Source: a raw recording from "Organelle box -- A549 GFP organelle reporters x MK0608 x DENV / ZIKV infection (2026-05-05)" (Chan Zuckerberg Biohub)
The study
Live A549 human lung adenocarcinoma cells, each well carrying one GFP organelle marker and one mCherry virus reporter, are imaged in 3D every 6 h with or without dengue or Zika virus, and with MK0608 (an inhibitor of viral genome replication) or its solvent DMSO.

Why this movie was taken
It is one of 16 fields of well F2, the uninfected DMSO control, for comparison with uninfected MK0608 (F3) and Zika-infected DMSO (F4) wells; it was not chosen for what it shows. Top left: GFP-TOMM20, mitochondrial outer membrane (maximum projection, perhaps not the cells' whole depth). Top right: label-free phase, one plane. Bottom left: mCherry pAL17, a Zika translocation sensor; from general knowledge, such sensors are anchored in the endoplasmic reticulum and move to the nucleus when cut by the viral protease. Bottom right: merge, GFP green, mCherry magenta. Spinning-disk confocal, 0.353 µm per pixel; four frames, at 0, 6, 12 and 18 h after the first. Contrast is fixed, gamma 0.7; bright parts can saturate. Bleaching, drift and focus are uncorrected. Cells can move, divide or detach unseen between frames.

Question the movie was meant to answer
Without virus or drug, what do the mitochondria, cell layer and sensor distribution look like over 18 h, and does anything change?

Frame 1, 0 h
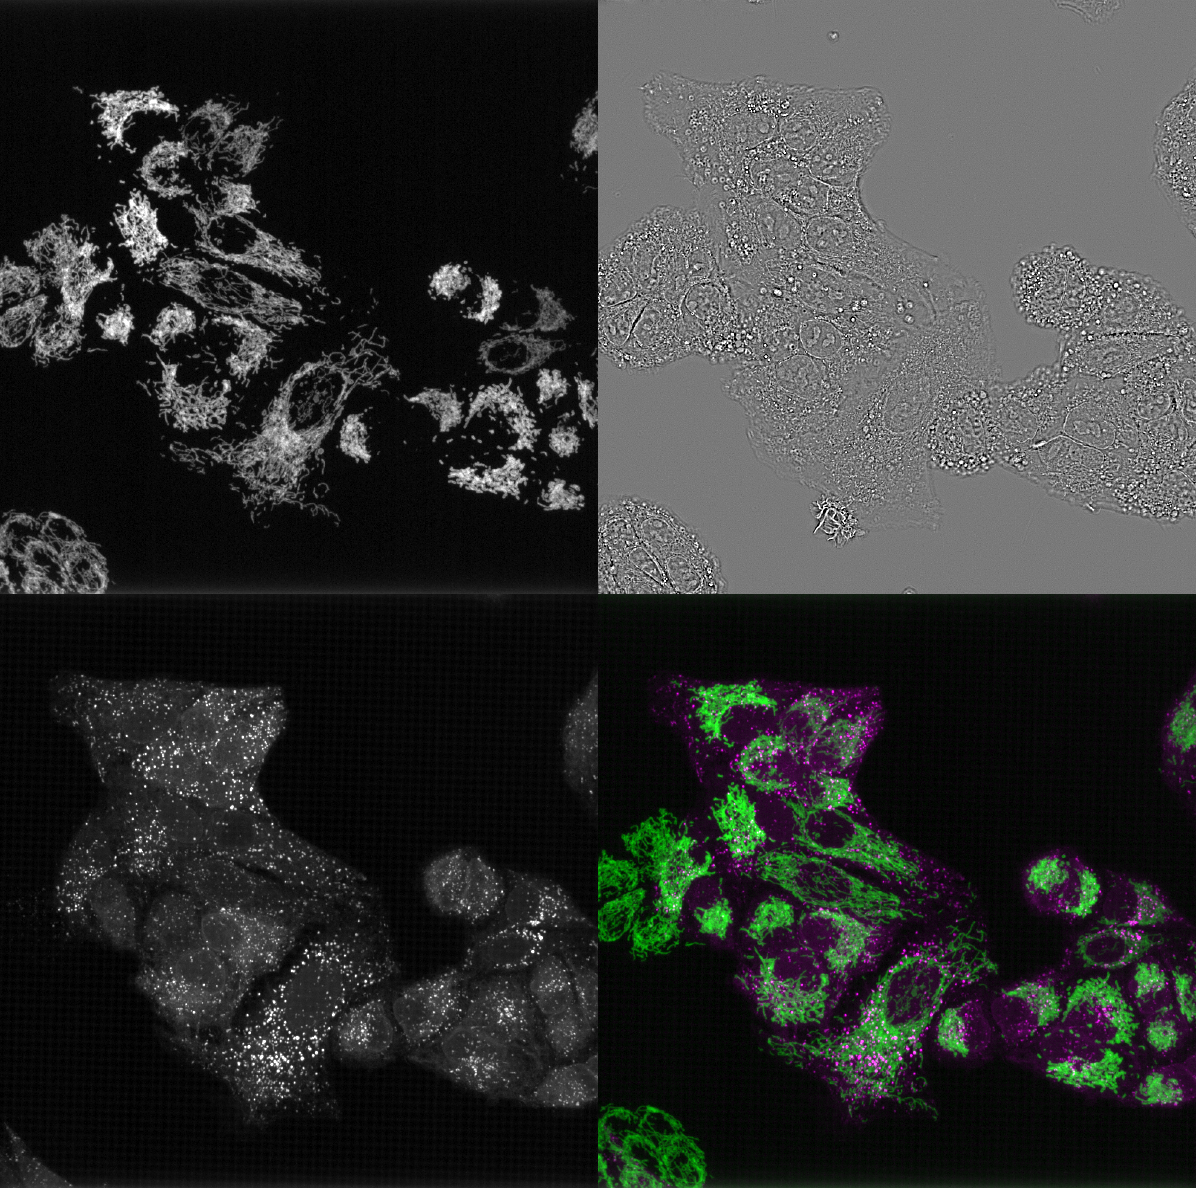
These A549 cells are epithelial cells growing as flat islands, with bare substrate left between them. GFP-TOMM20, part of the import complex of the mitochondrial outer membrane, outlines a network that cells remodel by fusion, fission and transport along microtubules. The sensor should sit on the endoplasmic reticulum until a viral protease releases its mCherry to the nucleus. With neither virus nor drug, this well shows how much organelle and reporter behaviour varies by itself.

Mitochondrial architecture already differs between neighbours. Spread or elongated cells in the central island hold long filaments that surround the nucleus and reach outward, while many others pack short, dense mitochondria to one side of it. Cell shape, cycle stage or clonal differences could explain this; the projection also makes thicker cells look more compact.

The sensor appears as a diffuse haze plus many bright puncta, densest in the large spread cell at the island's lower end, whose nucleus stays darker than its cytoplasm. Puncta are not expected of a purely reticular protein; they are probably lysosomes or autophagosomes holding acid-resistant mCherry, or aggregates. Some peripheral cells carry TOMM20 but almost no sensor, so expression is uneven. No nucleus stands out as sensor-filled, as expected without protease.

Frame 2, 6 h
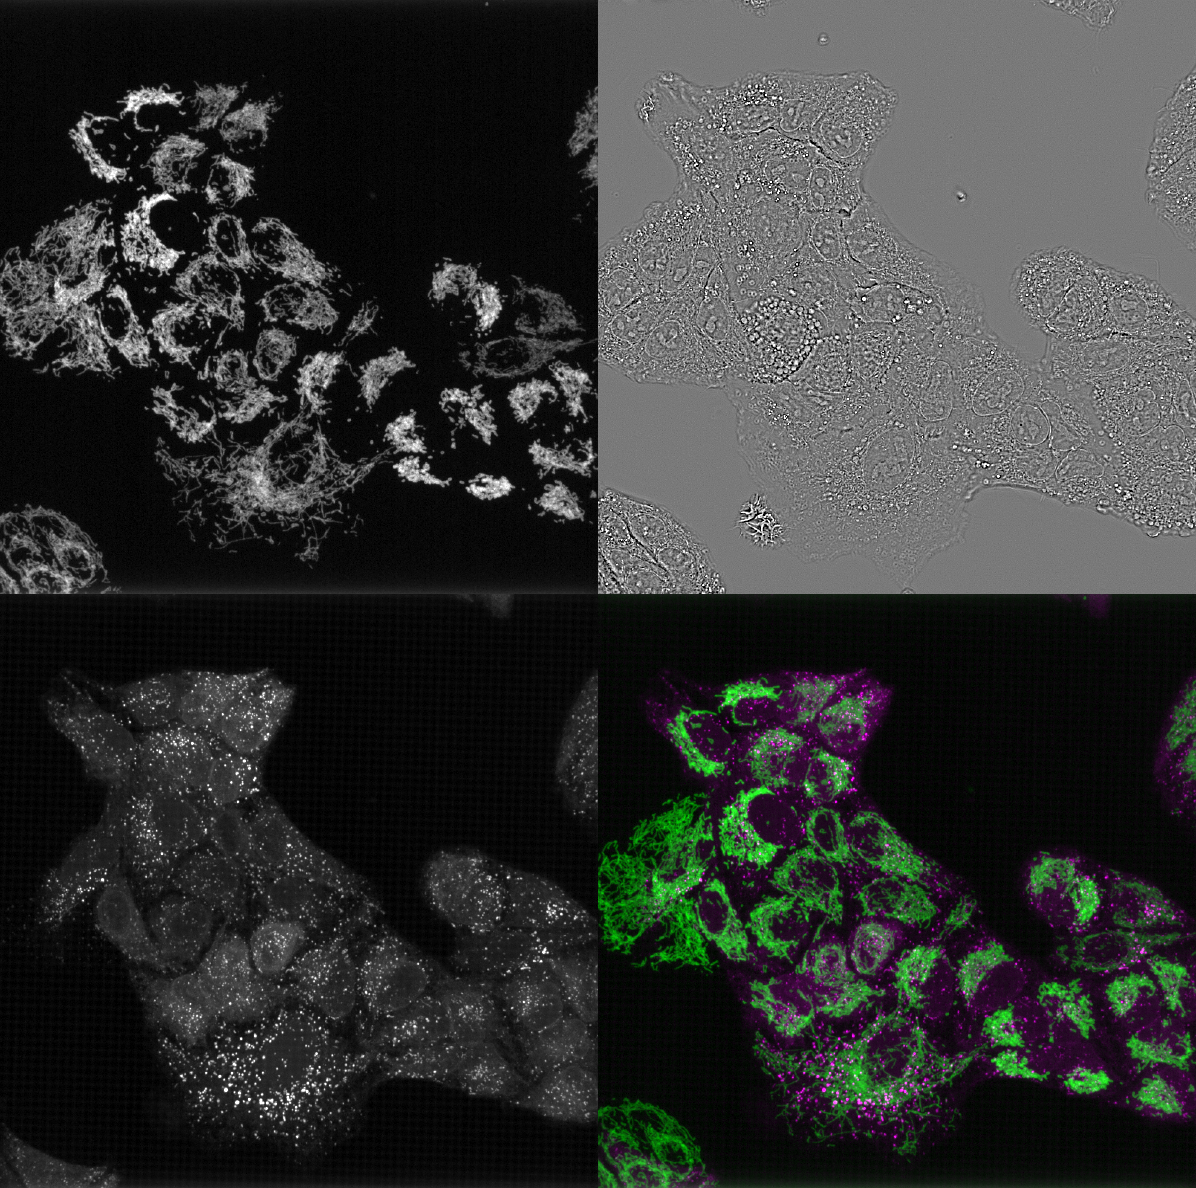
The cells are spreading and packing more nuclei into the islands, and their mitochondria are re-sorted with them. Cells cover about 60% of the field, up from 53%. Where the two elongated cells with long filaments lay, four rounder mitochondrial territories now sit, each around its own nucleus. Unseen divisions would explain this, but the upper two territories share TOMM20 very unequally, so a neighbour may have moved in. The sensor-poor cells on the island's left have instead spread their networks over about a quarter more area. Fixed clonal differences alone would not predict such changes, although identities are uncertain across the gap.

The central and right-hand islands now share a broader bridge: the rounded cell at their contact has probably flattened or moved, and neighbours have filled in. No mitosis is caught. One thick cell in the left-central area is now packed with refractile granules. The large lower cell has fanned out, carrying filaments into its thin margin.

That cell keeps its sensor puncta and a nucleus slightly darker than its cytoplasm. One small central cell has brighter diffuse sensor, probably from thickness or expression, but its likely nuclear region is still dimmer than the haze around it. The sensor outlines several nuclear envelopes, as an endoplasmic-reticulum protein would, and shows no sign of translocation.

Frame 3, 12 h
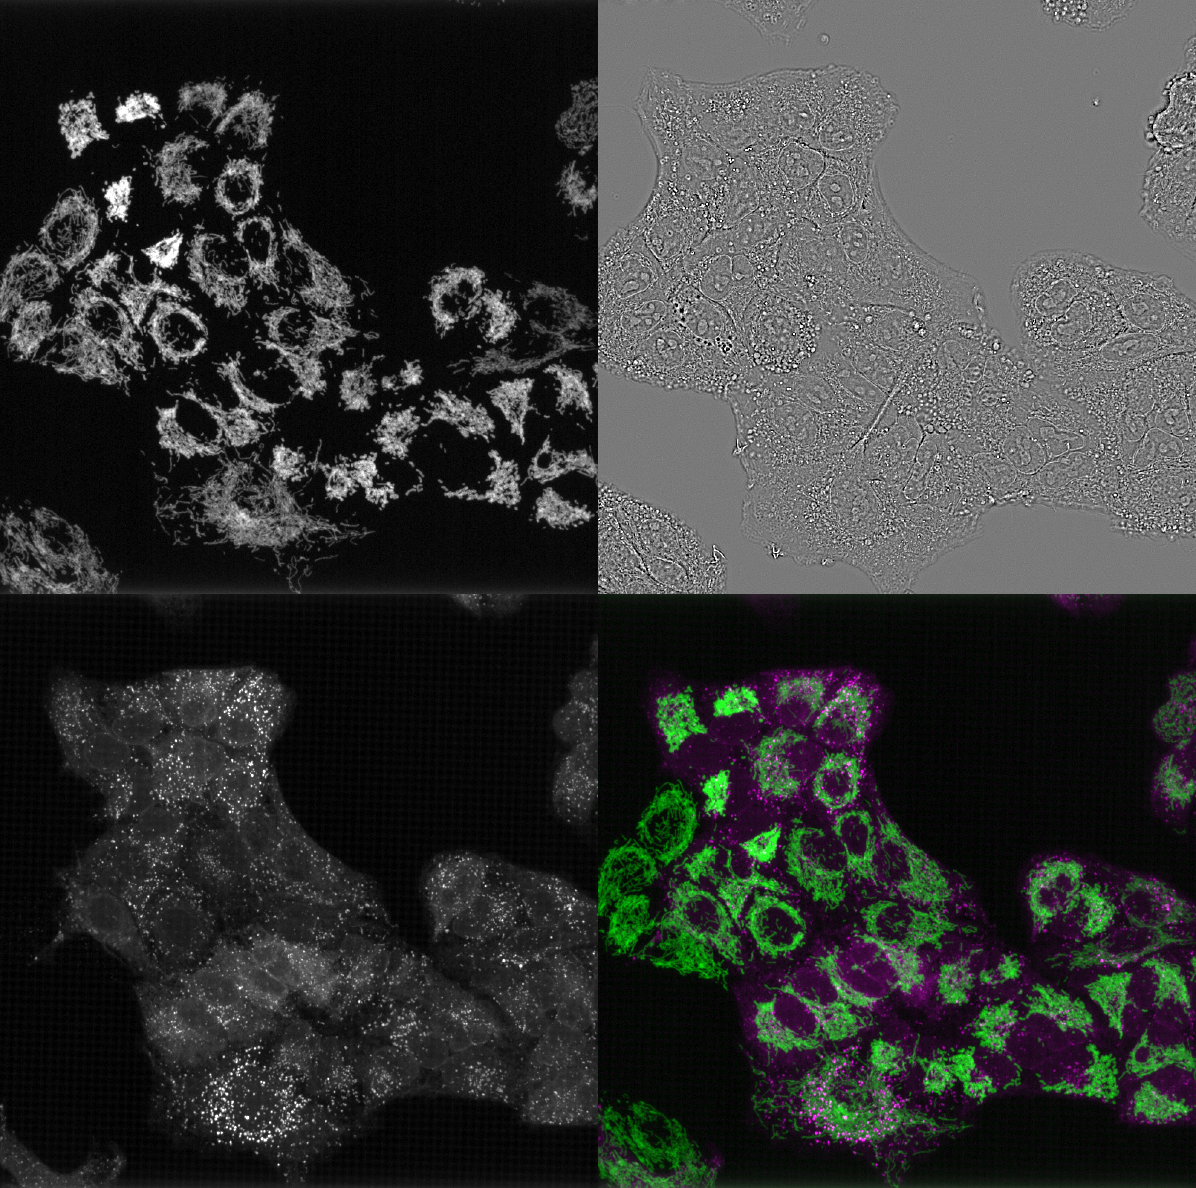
The cells are probably dividing between frames and sharing out their mitochondria. The cell with a bright TOMM20 crescent in the upper central island is gone; two small, compact, bright territories now lie nearby, each with close to 45% of the crescent's TOMM20 signal. That near-equal split fits two daughters, since other human cells partition mitochondria evenly at division with the motor Myo19 (PMC4228054); the division itself went unseen. At the right edge one cell has rounded up into a blebbing, two-lobed body with its mitochondria dispersed throughout, probably late mitosis, though contraction or injury is possible. The sensor-poor left cells have not shrunk back: their network covers the same area, now as separate outlines around individual nuclei.

A new change begins in one left-hand cell, where small dark vesicles appear around the nucleus. Its mitochondria still form a filamentous ring. The large lower cell keeps long filaments, but its sensor puncta ring the nucleus more tightly, their median distance from its centre falling from about 21 to 15 µm, perhaps by inward lysosome transport. Compact mitochondrial territories have appeared beside it, toward the bridge, which remains closed.

Diffuse sensor is brighter across a group of central cells. Their nuclei can be matched in phase and stay at about 0.7 of the surrounding signal, so this is more cytoplasmic sensor or thickness, without nuclear translocation.

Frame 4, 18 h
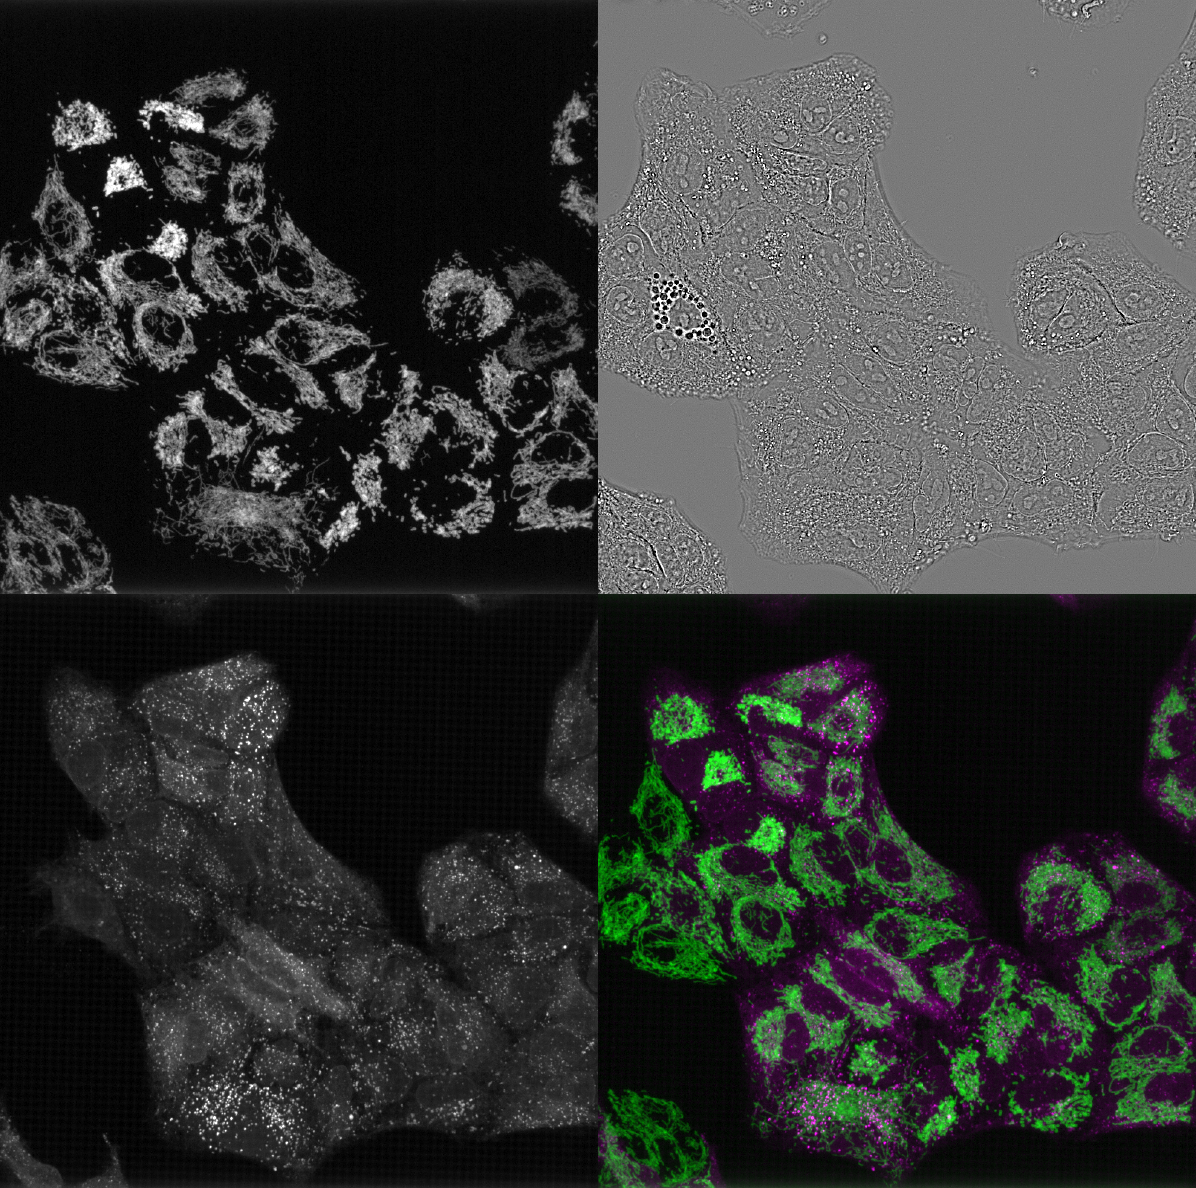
The cells keep spreading, now over about 68% of the field, and their mitochondria follow. Toward the bridge, compact TOMM20 clusters have opened into broad crescents around nuclei. Those mitochondria stay short, while several central cells now show longer filaments, so spreading and elongation need not go together. The upper island margin has split into two lobes, probably through local retraction or divergent migration.

The clearest change is in one left-hand cell, where the dark vesicles seen at 12 h have multiplied and enlarged, the largest to about 2 µm, and crowd around the nucleus. Its mitochondrial ring has broken into short fragments, and it has lost most of its few bright sensor puncta while keeping its haze. The vesicles are dark where dense nucleoli are bright, which favours fluid-filled vacuoles over lipid droplets, though focus can reverse phase contrast. Immediate neighbours lack them, but similar cells occur elsewhere in this well, so this happens without virus or drug.

The large lower cell's sensor puncta stay clustered. Its nucleus now lies toward the free margin, and the puncta have regrouped from a ring into two masses on the island side of it. Diffuse sensor is bright in two neighbouring elongated central cells, yet both nuclei remain dimmer than the cytoplasm around them. Over 18 h, this control shows substantial organelle remodelling but no sensor translocation.

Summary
These A549 cells form adherent islands whose mitochondria are redistributed by transport, fusion and fission as the cells spread, crowd, move and probably divide. TOMM20 reports the resulting architecture, not mitochondrial activity. Cells covered 53, 60, 64 and 68% of the field at 0, 6, 12 and 18 h. At 0 h, long perinuclear networks coexisted with short, dense, one-sided clusters. By 6 h, four rounder territories occupied the place of two elongated central cells, cells had filled the gap between the central and right-hand islands, and the sensor-poor left cells had spread their networks. By 12 h, the upper central crescent had been replaced by two compact territories with near-equal TOMM20, a probable unseen division; a right-edge cell had rounded up; and one left-hand cell had small dark vesicles. By 18 h, those vesicles were large and that cell's mitochondria fragmented, while mitochondria near the bridge had opened into crescents. The large lower cell stayed recognisable; its sensor puncta ringed the nucleus at 12 h and formed two clusters beside it at 18 h. Diffuse sensor brightened in some central cells without nuclear translocation.

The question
The movie answers most of it. All four frames show that uninfected, solvent-treated cells keep varied mitochondria and a coherent, growing layer while both rearrange; 0 and 6 h show the bridge broadening, 12 and 18 h its persistence. The sensor stays as haze plus puncta with uneven expression. Nuclei measured in the large cell at every time, and in the brightest central cells at 6, 12 and 18 h, carry about 0.7–0.9 of the surrounding haze; clearly translocated nuclei in a Zika-infected field of the same experiment reach three to five times theirs at 18 h. A similar endoplasmic-reticulum reporter likewise showed no nuclear increase in mock-infected cells (PMC9640912). Six-hour gaps obscure divisions and identities, and one field cannot establish the well's average or any drug or virus effect.

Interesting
1. The left-hand cell's dark perinuclear vesicles are absent at 6 h, small at 12 h and up to about 2 µm at 18 h, as its mitochondria fragment. They could be swollen endolysosomes, macropinosomes or, less likely from their contrast, lipid droplets. Enlargement is fairly certain, identity is not. Similar cells appear in other fields of this well, so vacuolation alone should not be credited to virus. Lipid dye, LAMP1 labelling and faster phase imaging would separate these.

2. The large lower cell keeps abundant sensor puncta and long mitochondria throughout, with no visible division. It could be polyploid or senescent-like, with an enlarged lysosomal load; confidence is high for persistence, low for state. DNA content, p21, senescence-associated β-galactosidase and LAMP1 colocalisation would test this.

3. A cell in the left-central area is packed with refractile granules at 6 h; a granule-ringed cell with a neat mitochondrial ring lies there at 12 h, and at 18 h the ring remains but the granules are far less prominent. If it is one cell, it may have cleared or dispersed storage vesicles, or flattened after rounding. Identity is moderately likely, mechanism uncertain. Imaging every 10 minutes with nuclear, lipid and lysosomal markers would distinguish these.

